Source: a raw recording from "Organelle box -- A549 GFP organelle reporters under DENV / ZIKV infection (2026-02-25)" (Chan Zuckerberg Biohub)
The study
Live A549 human lung adenocarcinoma cells, each well carrying one GFP-tagged organelle marker, were imaged in 3D every 6 h on a spinning-disk confocal in four conditions: two uninfected replicate wells, Dengue-infected and Zika-infected.

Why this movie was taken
It is one of 9 fields from the Dengue well (C2) with this marker; the others are 9 Zika fields (D2) and 18 uninfected fields (A2, B2), collected so that conditions can be compared. Nobody chose it for its content. Left panel: GFP-tagged MAP1LC3B, a marker for autophagosomes, as a maximum projection that may not span the whole cell depth, shown with gamma 0.7 and fixed contrast; the brightest parts can saturate. Right panel: label-free phase of the same field, one plane. Scale 0.352 µm per pixel. There are only 4 frames, at 0, 6, 12 and 18 h after the first; filming began a few hours after virus was added, and the dose is not given. No channel reports which cells are infected. Cells can move, divide or detach unseen between frames. Bleaching, drift and focus are uncorrected. Fields of one well may overlap and are not independent replicates.

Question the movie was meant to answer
Do the GFP-MAP1LC3B signal and the appearance of the cells change over 18 h in the virus-treated well, and if so, how, compared with uninfected wells?

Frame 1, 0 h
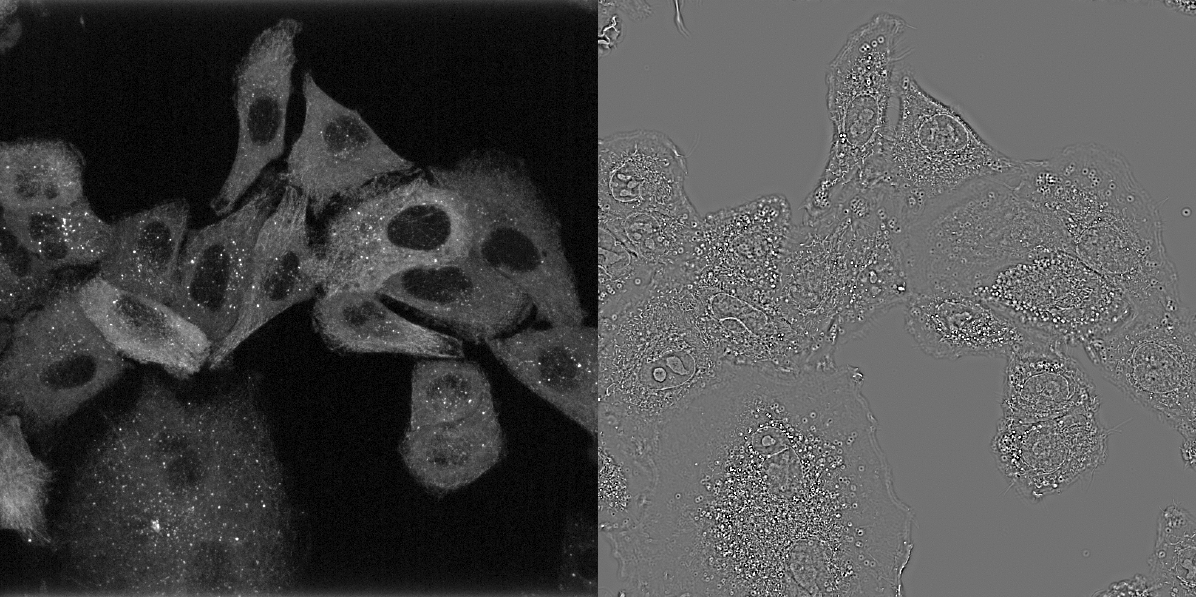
A549 cells maintain a cytosolic pool of LC3B and draw on it for autophagy: when a membrane cup forms around cargo, LC3B is joined to lipid and stays on the autophagosome until it fuses with a lysosome. GFP-MAP1LC3B therefore reports both the pool, as diffuse signal, and autophagosomes or autolysosomes, as puncta. Puncta number reflects formation minus clearance, so a rise could mean either induction or blocked degradation. In other work, dengue virus, which replicates on remodelled ER, induces autophagy and lipid droplet breakdown, and can later impair clearance; this series asks whether anything similar appears here.

At this point autophagy looks basal to moderate and uneven between neighbours. Most LC3B is diffuse and lower in the nuclei, and several cells in the cluster carry scattered puncta, many near the nucleus, while others have few. Fine fibres in some cells probably show LC3B along microtubules, which it is known to bind. One very large, flattened cell, apparently with more than one nucleus, holds many small puncta over dim cytosol. Phase shows attached, spread cells packed with refractile granules, probably lipid droplets and other vesicles, without obvious death. None of this identifies infected cells, and uninfected A549 cells could look the same.

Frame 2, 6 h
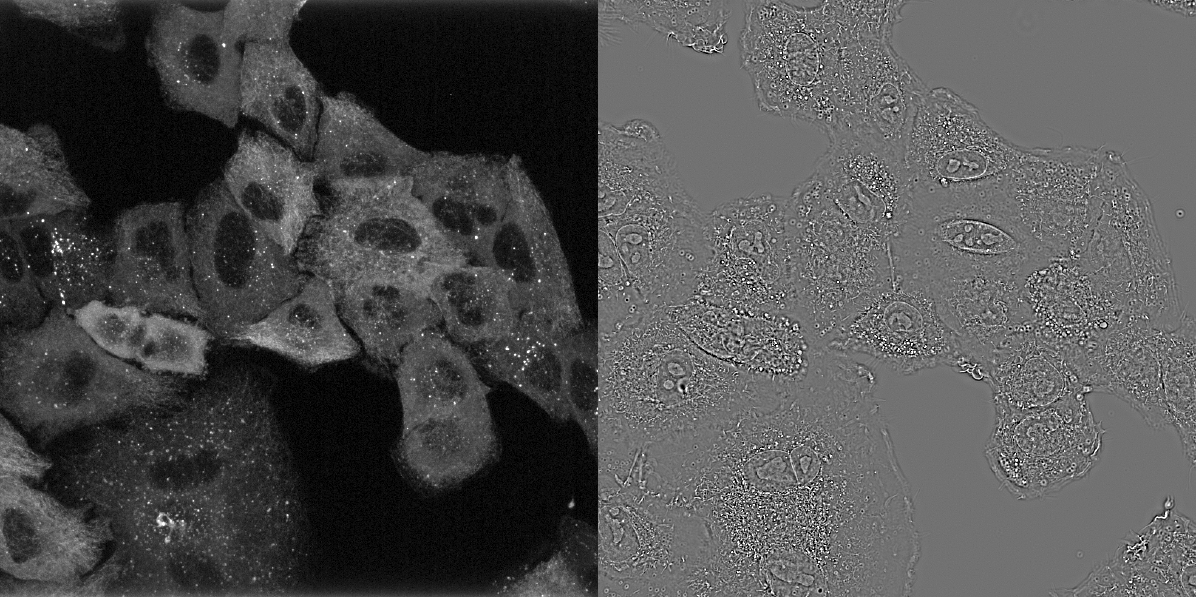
The A549 cells moved and repacked over these 6 h and at least one probably divided, while autophagy stayed at about the same overall level, near 25 puncta per 1000 µm² of cell area at both times. The elongated cells of the central cluster are now broader and polygonal, with closer contacts, as expected when epithelial cells crawl and rejoin neighbours. The brightest cell, which had one nucleus at 0 h, has been replaced by two compact, abutting cells of the same brightness with few puncta. In other work autophagosome synthesis is shut down in mitosis and restored once division is complete (PMC7138195). Other identities are uncertain across the gap.

Most GFP-MAP1LC3B is still diffuse. Larger, brighter puncta crowd one cell at each side of the cluster. The left cell already had its group, but its diffuse LC3B has dropped by about 40% while the field as a whole has not dimmed. The pool may have moved onto membranes, or the cell may have thinned as it spread. In the giant cell the bright juxtanuclear patch has grown from about 8 to 17 µm² and is partly ring-shaped, perhaps clustered autolysosomes.

Several cells show fewer coarse refractile granules, but uninfected fields lose them over the same interval and focus differs, so this is no sign of dengue-driven lipid droplet use. Widespread rounding or death is not evident.

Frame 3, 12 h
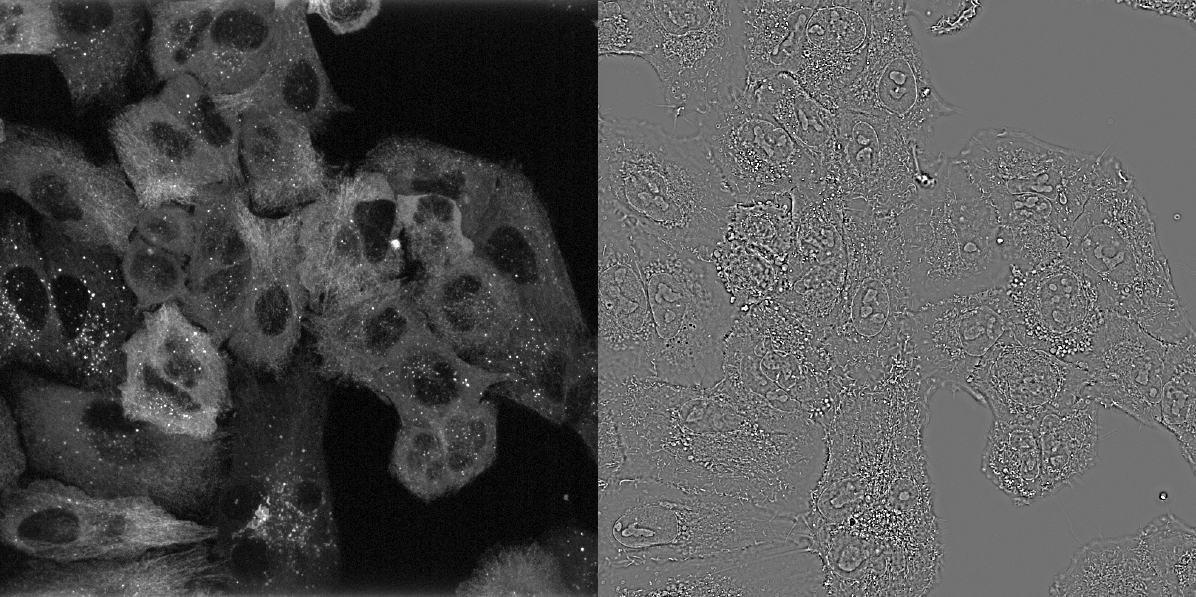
Autophagy now differs more between cells, with no field-wide rise (still about 25 puncta per 1000 µm²), while the A549 sheet fills in and rearranges. The bright, compact pair, probably recent daughters, has spread and flattened. It had only a few small puncta at 6 h and now has clusters beside its nuclei, so autophagosomes have probably accumulated as the cells respread, though flattening also makes puncta easier to resolve. A second compact, granule-packed pair nearby, with few puncta, may be a later division; no mitosis was caught.

The puncta-rich left cells hold bright vesicles over dim cytosol. If identities hold, the right-hand cell of this pair was about as bright as its neighbours at 0 h, so low expression alone does not explain it; more LC3B on membranes, slow clearance, or thinning as these cells spread remain possible. The giant cell has narrowed as neighbours moved in, and its scattered puncta now gather around the juxtanuclear patch, their typical distance from the middle of the group falling from about 23 to 12 µm. Contraction, dynein-driven transport toward lysosomes, or both could do this.

Coarse granules persist in many cells. Most cells stay attached, and none of these changes is specific to dengue.

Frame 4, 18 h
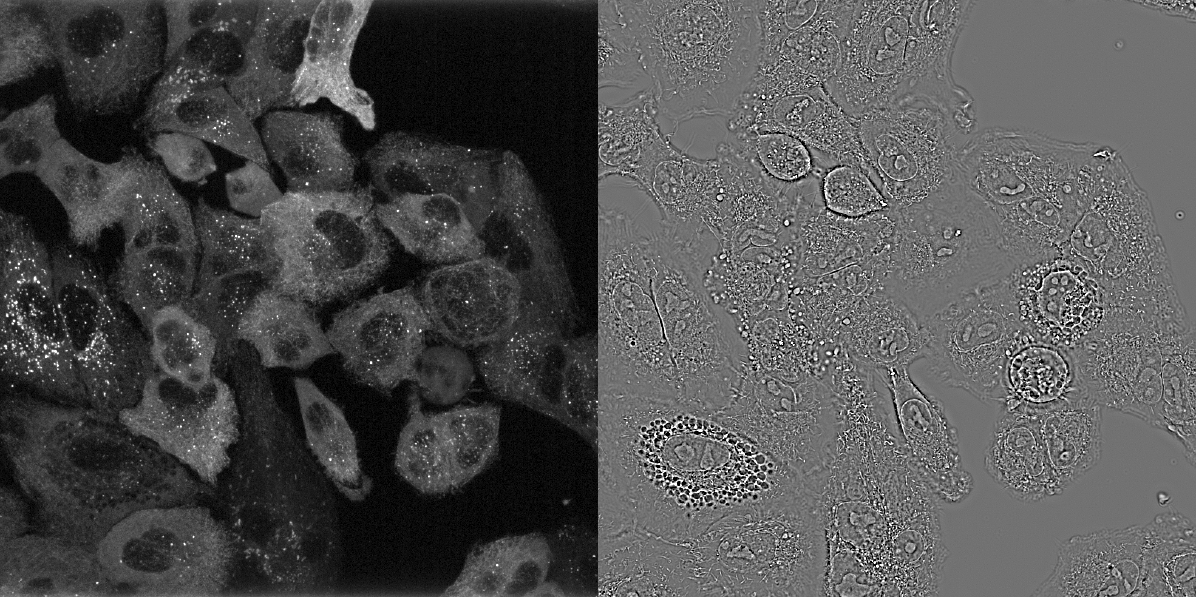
Autophagosomes or autolysosomes build up further in some cells, lifting the field to about 29 puncta per 1000 µm² and the share of GFP-LC3B in puncta from about 2.6 to 3.8%. Most of the net gain lies in the dim left-hand pair, but several central cells that held only a few at 12 h also carry perinuclear clusters now. Induction, slower clearance or both could do this; cell exchange and focus may contribute. The giant cell goes the other way: its bright patch is gone and its puncta are fewer and dimmer, though those left still lie among its nuclei.

Two compact cells facing each other, with smooth LC3B and almost no puncta, are probably new daughters. The earlier compact, puncta-poor pair now appears spread and punctate, if identities hold, suggesting puncta return as cells respread.

Within this interval a lower-left cell has filled with round vacuoles, mostly 1 to 2 µm and up to about 3 µm wide, around its nucleus. Diffuse LC3B is dimmer inside them and does not outline them, and they are dark in phase where droplet-like granules are bright, so they are more likely watery vacuoles than lipid droplets. A smaller, granule-packed cell on the right resembles it. Beside the latter, a dim, rounded cell may be dividing or dying. Two other Dengue fields also show vacuole-filled cells at 18 h, while no equally clear case appears in three uninfected fields. This fits infection, though stress can do the same. In Zika-infected myoblasts, similar vacuolation was linked to dilated ER (PMC7508361). Most cells remain attached.

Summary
A549 cells join LC3B from a cytosolic pool to forming autophagosome membranes, and lysosomes later clear them. GFP-MAP1LC3B puncta therefore show the balance of formation and clearance, not the rate of either. At 0 h most LC3B was diffuse, with scattered puncta that differed between neighbours. By 6 h the cells had crawled and repacked, one bright cell had probably divided, and puncta density was unchanged, although a punctate left-hand cell had lost about 40% of its diffuse LC3B and the giant cell's juxtanuclear patch had doubled. At 12 h the sheet was filling in, the bright pair had spread and gained puncta beside its nuclei, and the giant cell had narrowed with its puncta gathered near the patch. By 18 h puncta had increased, mostly in the dim left-hand pair but also in central cells, while the giant cell's patch was gone. Vacuoles also surrounded the nuclei of at least two cells. Most cells stayed attached and probably continued dividing; infection status and some identities remain unknown.

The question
Partly. In this field the share of GFP-LC3B in puncta stays near 2.1 to 2.6% through 12 h and reaches 3.8% at 18 h, while diffuse LC3B shows no uniform rise. Two other Dengue fields also rise from 0 to 18 h (1.2 to 2.4% and 2.3 to 6.2%), whereas three uninfected fields fall (1.7 to 1.1%, 2.1 to 1.5%, 2.4 to 1.3%). At 18 h vacuole-filled cells stand out in all three Dengue fields, without an equally clear case in the uninfected ones, although one of those holds a rounded cell packed with coarse, out-of-focus vesicles at 0 h. Widespread death is not seen in this field. The changes therefore differ from the uninfected fields in a direction that fits dengue; other work reports more LC3 puncta in dengue-infected A549 cells (PMC8540618). They do not prove it is the cause: infected cells are unmarked, the Dengue fields share one well, and the uninfected sheets became more crowded (76 to 89% cover at 18 h against 51 to 79%), which could itself lower puncta.

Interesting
1. Round vacuoles, mostly 1 to 2 µm and up to about 3 µm, fill the perinuclear cytoplasm of a lower-left cell within one 6 h interval, and a cell on the right resembles it. LC3B does not outline them and diffuse LC3B is dimmer inside those of the lower-left cell; being dark in phase, they are probably watery, such as dilated ER or swollen endosomes, rather than lipid droplets. The vacuoles are clear, their identity is not. Lipid, endosome and ER markers with viral NS3 or dsRNA staining would test this.

2. The left-hand pair accumulates bright puncta over dim cytosol, most strongly at 18 h, and supplies most of the field's late net gain. Its right-hand cell, if the same one, started about as bright as its neighbours, so low expression alone does not explain it; a pool shifted onto membranes, stalled clearance or thinning could. The accumulation is fairly certain, the cause is not. Bafilomycin and a tandem mCherry-GFP-LC3 reporter would separate induction from blocked flux.

3. Compact, probably newly divided cells have few puncta, and at least one pair gains them as it respreads between 6 and 12 h. Autophagosome synthesis is known to stop in mitosis and resume afterwards (PMC7138195), but flattening also makes puncta easier to resolve. Confidence is low to moderate. Imaging every 10 min with a chromatin marker, full-depth puncta counts and an early omegasome marker in uninfected cells would test it.

